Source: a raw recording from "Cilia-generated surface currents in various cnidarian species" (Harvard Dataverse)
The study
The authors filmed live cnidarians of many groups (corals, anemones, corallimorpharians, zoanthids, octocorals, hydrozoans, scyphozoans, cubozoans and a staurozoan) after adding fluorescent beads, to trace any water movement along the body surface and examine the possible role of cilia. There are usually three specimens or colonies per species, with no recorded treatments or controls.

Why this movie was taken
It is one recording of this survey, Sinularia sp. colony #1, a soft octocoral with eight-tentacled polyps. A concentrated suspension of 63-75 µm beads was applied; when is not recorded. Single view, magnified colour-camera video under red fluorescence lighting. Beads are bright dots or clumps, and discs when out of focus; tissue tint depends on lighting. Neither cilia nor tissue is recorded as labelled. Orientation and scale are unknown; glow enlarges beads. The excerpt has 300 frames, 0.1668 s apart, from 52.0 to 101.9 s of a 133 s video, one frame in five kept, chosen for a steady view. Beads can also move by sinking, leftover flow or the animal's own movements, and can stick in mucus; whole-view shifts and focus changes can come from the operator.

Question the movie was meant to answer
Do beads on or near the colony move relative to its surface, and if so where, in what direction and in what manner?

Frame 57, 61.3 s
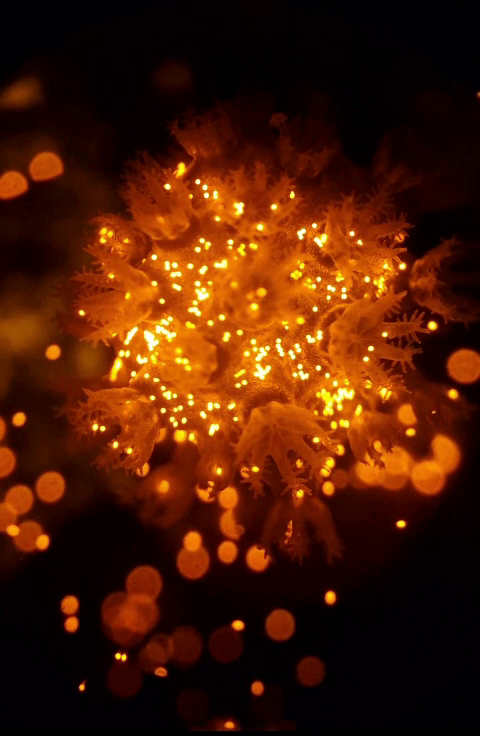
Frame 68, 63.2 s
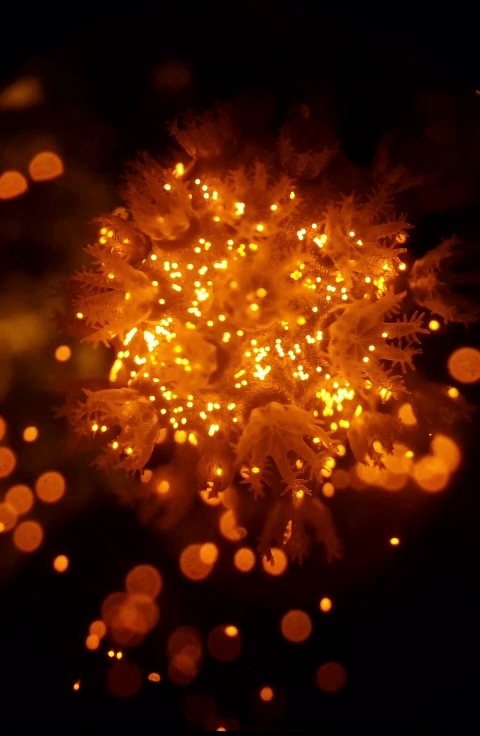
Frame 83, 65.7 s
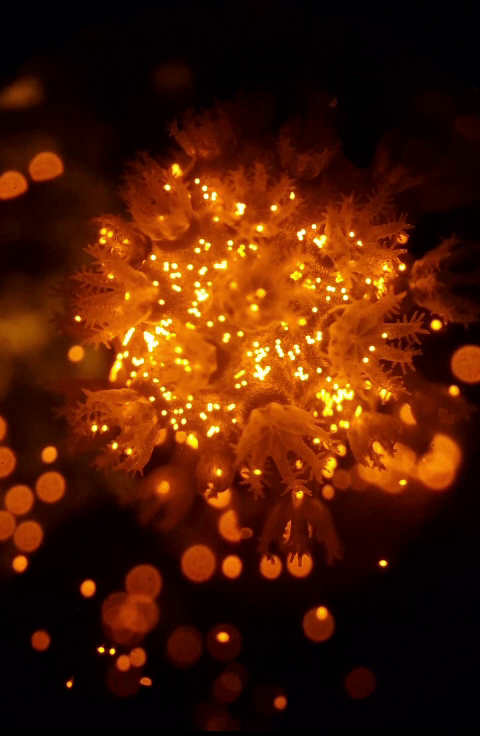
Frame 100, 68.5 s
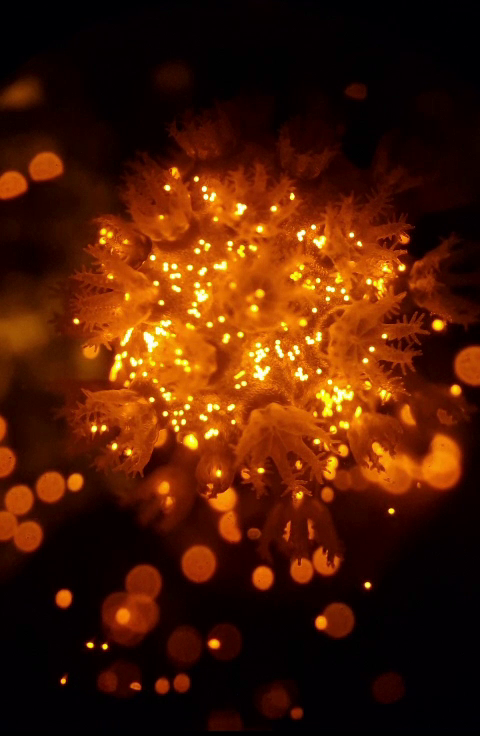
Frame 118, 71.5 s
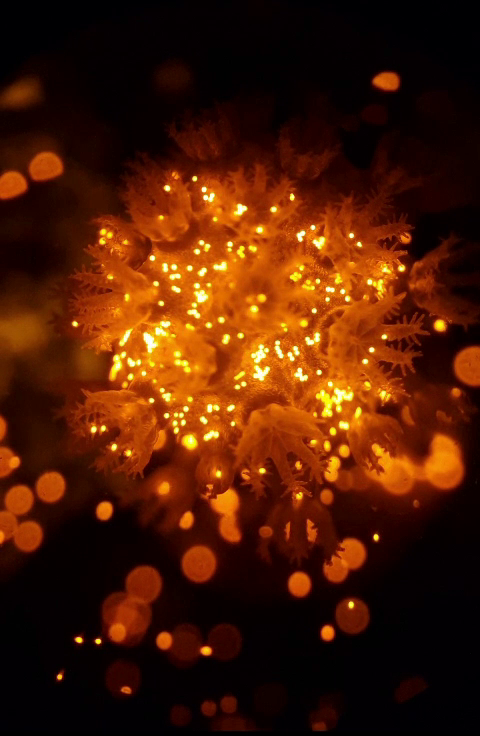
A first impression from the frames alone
Several drifting discs slow down and park permanently, mainly downstream of the colony. Seen: a large disc under the lower-left side stops near 62-64 s. A dim disc below the right side moves right from 61 s, slows and stays put from about 80 s. One of the bunched discs on the rising side is parked from about 82 s, and two more farther right become nearly still around 88-92 s. All remain to the end while other beads pass over or beside them. Earlier notes read the lagging inner discs as water slowed by tissue. Inference: they were landing on a solid surface behind the colony, so part of the claimed near-tissue speed gradient may instead be a floor boundary layer plus sedimentation. Their similar strong blur suggests a shared deep plane. It also suggests that away from the viewer is roughly downward.

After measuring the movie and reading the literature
Drifting beads sink and land beside the coral
Six out-of-focus beads drifting beside this soft coral grew blurrier, slowed and stopped while others still drifted past, which is best explained by beads sinking onto a surface below and not by anything the coral does.

What this clip cannot settle comes first. No surface is visible under the parked discs in the main movie, there is no dish without an animal, and blur is not calibrated to depth. Landing on a floor is therefore inferred.

What is seen is firm. Six of six discs followed slow and stop, at times close to those the first reader gave: lower left about 64-66 s, dim right about 79 s, the bunched disc about 83-85 s, two farther right about 91-93 s, and one at the rim that the reader did not name. The six were picked because they park. The view is steady while the colony centre moves 6 px, so the stopping is not a camera effect, nor are those discs riding on the colony centre.

Blur grew in all six as they drifted, and levelled off with the stop in the four tracked throughout. Tentacles cut across some passing discs, so more blur there means deeper. The paper describes a stereomicroscope over shallow water and slowly sinking beads. Sinking on to a surface is the simplest account. Beads also arrive and stay in both other colonies, 21 against 2 departures and 4 against 0, though the main movie's own count, 28 against 17, was not clean. The blur signature was clean in only 2 of 8 arrivals tried in movie 3.

Slowing near the floor is less certain. Close to final blur, speed falls with remaining blur in five of six beads; the rim bead fails, and two beads speed up before they slow. Remaining blur explains 0.80 of log-speed variance without the rim bead but 0.30 with it; adding colony distance gives 0.44 and adding time 0.53. Using each bead's own final blur builds in some agreement. The one rim bead, slow at a large gap, suggests that slowing near tissue is not wholly a floor effect.

Nine of twelve parked discs have similar blur, as the reader said; three at far left are clearly sharper. A tilted floor fits, but mainly because of those three.

One disc did not stay put: it hopped about 13 px in a single step and parked again. Keeping one frame in five hides the move, and a codec fault is possible. The excerpt ends at 101.9 s, so 'permanently' means within it.

The nearest work opened shows particles slowing near a membrane wall and then depositing. The source paper gives the sinking rate but, in passages read, not this landing. What is left is a caution for measuring bead speeds here.

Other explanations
1. Mucus or tissue capture. For: source says beads adhere to the animal; F is beside tissue and breaks the gap law; unseen mucus sheets cannot be excluded. Against: A-E park off visible tissue; parked discs hold while colony centre moves 6 px. About 0.08; higher for F.
2. Flow dying away. For: adding time improves the six-bead fit (0.30 to 0.53). Against: midwater beads still move late; time alone explains 0.05, or 0.00 without F. About 0.02.
3. Dead water or density layer in open water. For: salinity was adjusted to near-neutral buoyancy; blur plateaus alone cannot distinguish a floor from a density level. Against: lateral motion stops completely close to moving beads, and positions hold to the end. About 0.05.
4. Camera, focus or codec. For: whole-image changes every 60 frames. Against: smooth slowing over tens of frames and neighbours moving independently. About 0.01 for the parking; open for B's hop.
5. Other vertical causes (local downward flow carrying beads to the floor) are not separated from gravity; they lead to the same landing.

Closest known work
PMC7231384 (opened, passages): nearest. Particles near a filtration membrane move more slowly closer to the wall, then fall in and deposit. Same kinematics; differs in scale, side view, driven cross-flow and permeation in place of gravity. Left as new: only that it happens in this coral recording.
PMC13111671 (opened, passages): source; gives sinking rate and no Sinularia currents; does not describe landing.
PMC13319206 (opened, passages): flow attenuates towards black-coral tissue; not a floor.
PMC7200650 (abstract only): ciliary vortices near Porites tissue; different mechanism.

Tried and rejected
- Whole-colony registration as camera check: measured colony motion, not the view.
- First circle refinement: jumped between overlapping discs.
- All-track blur trend: only 68% of moving windows grow; near-focus beads sit on the 5 px detection floor, so 'all beads sink' is not shown.
- Pooled Spearman 0.81: inflated by parked windows; replaced by moving-only tests per bead.
- Main-movie arrivals/departures (28/17): contaminated.
- Single tilted floor as established: rejected, rests on 3 far-left discs.
- My earlier claim that E was still moving at 91 s: withdrawn.

